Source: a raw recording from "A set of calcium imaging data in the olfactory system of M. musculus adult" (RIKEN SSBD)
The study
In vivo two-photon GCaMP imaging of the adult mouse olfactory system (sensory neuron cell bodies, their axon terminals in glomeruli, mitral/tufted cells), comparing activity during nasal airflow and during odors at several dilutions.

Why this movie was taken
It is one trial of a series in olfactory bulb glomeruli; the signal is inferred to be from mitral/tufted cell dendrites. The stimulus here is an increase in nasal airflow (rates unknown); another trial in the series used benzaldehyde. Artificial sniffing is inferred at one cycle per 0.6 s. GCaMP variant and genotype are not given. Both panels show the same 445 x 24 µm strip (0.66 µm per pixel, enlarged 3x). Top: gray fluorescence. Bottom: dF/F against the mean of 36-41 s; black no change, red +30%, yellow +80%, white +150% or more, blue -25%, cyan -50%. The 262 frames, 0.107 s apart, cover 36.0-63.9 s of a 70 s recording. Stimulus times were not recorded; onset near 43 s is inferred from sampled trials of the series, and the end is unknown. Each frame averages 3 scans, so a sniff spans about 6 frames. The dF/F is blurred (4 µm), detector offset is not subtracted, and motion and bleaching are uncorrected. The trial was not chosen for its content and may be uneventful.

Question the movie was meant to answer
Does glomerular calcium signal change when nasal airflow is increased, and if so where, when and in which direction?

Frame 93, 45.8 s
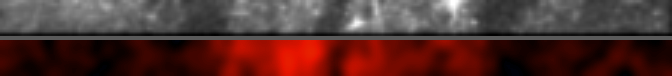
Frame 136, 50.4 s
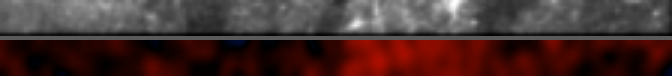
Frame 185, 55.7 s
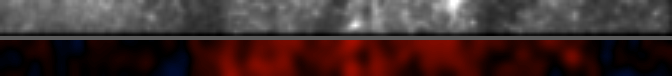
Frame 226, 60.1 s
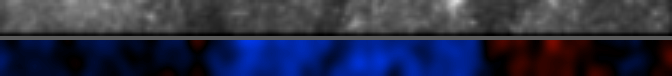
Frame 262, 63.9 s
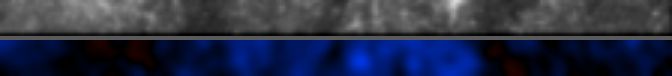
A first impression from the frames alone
Long, flat, pair-restricted undershoot after the raised state, converging on the same level in both glomeruli. Seen: from about 55.8 s both glomeruli drop below their resting range and hold near -12 to -13% until the end (about 8 s), with shallower sniff swings. The low zone ends at the outer borders of the pair. They reach almost the same mean although they differed at rest (one drifted down, one did not), in peak size and in adaptation. Inference: a shared low level suggests a floor, as if tonic synaptic drive or spiking that normally supports resting fluorescence were largely withdrawn, by adapted sensory neurons, depressed release or lingering presynaptic inhibition. Seconds of flat undershoot outlast ordinary GCaMP clearance. A sustained focus change at flow offset is the main non-neural alternative.

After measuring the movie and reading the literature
Two smell-map units dim after airflow boost
In one mouse trial, two neighbouring olfactory glomeruli that brightened during what is labelled an increase in nasal airflow then fell below their starting brightness for at least 8 seconds; why they did so is untested.

Three things come first. There is no flow record, no repeat airflow trial and no sensory-axon or static-fluorophore image, so the cause cannot be tested here. The shared floor proposed by the first reader came out against. And the dip is not perfectly limited to the pair.

In this one airflow trial, two adjoining glomeruli (2 of 2 that responded strongly) fell below rest from about 55.8 s and stayed there to the end of the clip. In both, 11 of 11 sniff cycles after 57 s lie below all 11 pre-stimulus cycles: -12.9±1.5% and -13.4±0.7%. All 13 spatial bins across them agree. The gray panel gives about -18%, because the panels treat detector offset differently. Weaker losses of 3-5% occur at both ends of the strip, and the far-right one also appears in the odor trial.

The dip looks like calcium rather than optics. Imposed shifts of up to two pixels barely change it, and sniff-locked swings shrink (ratios 0.50 and 0.62) more than brightness does (0.82 and 0.83), which dimming alone would not do. A local tissue movement is not fully excluded. Blur and averaging could not create it; offset and choice of baseline do set its size.

The equal depth is fragile. Measured from the two seconds before onset, the falls are 17.7 and 13.6% in gray units, since one glomerulus was already declining. Clear swings remain, so input is not withdrawn completely.

The odor trial offers one comparison. The neighbour glomerulus was driven harder (82 versus 56% in the peak cycle) but dipped only to about -6% for three cycles and kept its swing. The brightest one, suppressed by odor, rebounded to about +7%. Earlier activation alone therefore seems insufficient, on one glomerulus and one trial.

I favour reduced airflow-driven input after a high-flow period (about 45%). Simply lower flow after the step is close behind (about 30%): swings also shrank in one strip that did not dim and perhaps on the right, whereas the left glomerulus's swing held (0.93) and sniff phase returned to baseline. OFF suppression in the bulb is about 18%.

The nearest paper opened, PMC13066794, describes long post-odor suppression of excited mitral/tufted glomeruli and rebound of suppressed ones. PMC13116878 shows resting glomerular calcium is partly airflow-driven. What is left as new is the same kind of dip after an airflow step. The source paper could not be opened and may plot this trial.

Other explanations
(1) Flow after the step lower than before it, or altered nasal patency: about 30%. For: mean and swing fall together; swing also falls in strip x 188-204 and possibly on the right; no flow log. Against: left glomerulus swing ratio 0.93 [0.74-1.25] and phase back to baseline, both weak because the left swing is small and may be neuropil. 
(2) Mitral/tufted-intrinsic or circuit OFF suppression: about 18%. For: known after odors (PMC13066794). Against: brief and shallow in A after a larger odor response, 1 trial. 
(3) Focus or motion: about 5%. Shift at most 0.5 displayed px (0.33 µm); imposing shifts up to 2 px changes the pair's dip only between -16.4 and -18.8%; swing falls more than brightness. A local axial or vascular movement is not excluded; image texture did change slightly (r 0.96-0.97), and the strip at x~190-200 brightens in both trials. 
(4) Bleaching: about 2%. Step-like onset, mostly the pair, absent in A and B of the odor trial. Slow bleaching may explain the far-edge losses seen in both trials.

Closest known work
NEAREST: PMC13066794 (opened in passages): mouse Thy1-GCaMP6f mitral/tufted glomeruli; odor-excited ones are suppressed after offset, odor-suppressed ones rebound, lasting seconds or more. Same: cell type, sign, persistence; B's rebound in the odor trial fits. Differs: odor, not airflow. Left as new: a dip after an airflow step, n=1 trial, deeper than the same glomerulus shows after odor. 
PMC13116878 (opened): nostril plugging lowers basal glomerular calcium, none silent. Same: airflow-driven resting component. Differs: 40-80 min plug, no step. 
PMC8059884 (opened): MT suppression usually accompanies glutamate below baseline. Same: candidate mechanism. Differs: during odor. 
PMC3027679 (opened): deodorized airflow patterns M/T cells in rat; no post-step undershoot in passages read. 
PMC7378796 (opened): sniff-locking, no flow step. 
PMC4585128 (opened): peripheral origin of odor habituation; no undershoot passages found. 
PMC6397952 (opened): odor concentration steps at constant airflow. 
PMC3610170 (opened): no matching undershoot in passages read.

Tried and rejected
Pure dimming (swing falls more than brightness); residual shift; global bleaching; saturation (0.04%); frozen frames; changed sniff rate (1.66 Hz throughout); the shared floor (baseline, offset, sub-region tests); prior activation as sufficient cause (1 glomerulus). Strict pair restriction was narrowed after a check. A check failed (unsupported argument), replaced by; a check had no searches left. 
Data handling: dF/F is blurred by 4 µm and both glomeruli are far wider, so blur cannot create the dip, though it may smear it into the 9 µm gap. Three-scan averaging lowers swing equally before and after. 8-bit display, gamma and offset affect its size, not its sign; it appears in both panels. The clip stops at 63.9 of 70 s, so recovery is unseen; the 36-41 s reference sets the apparent match of the pair.

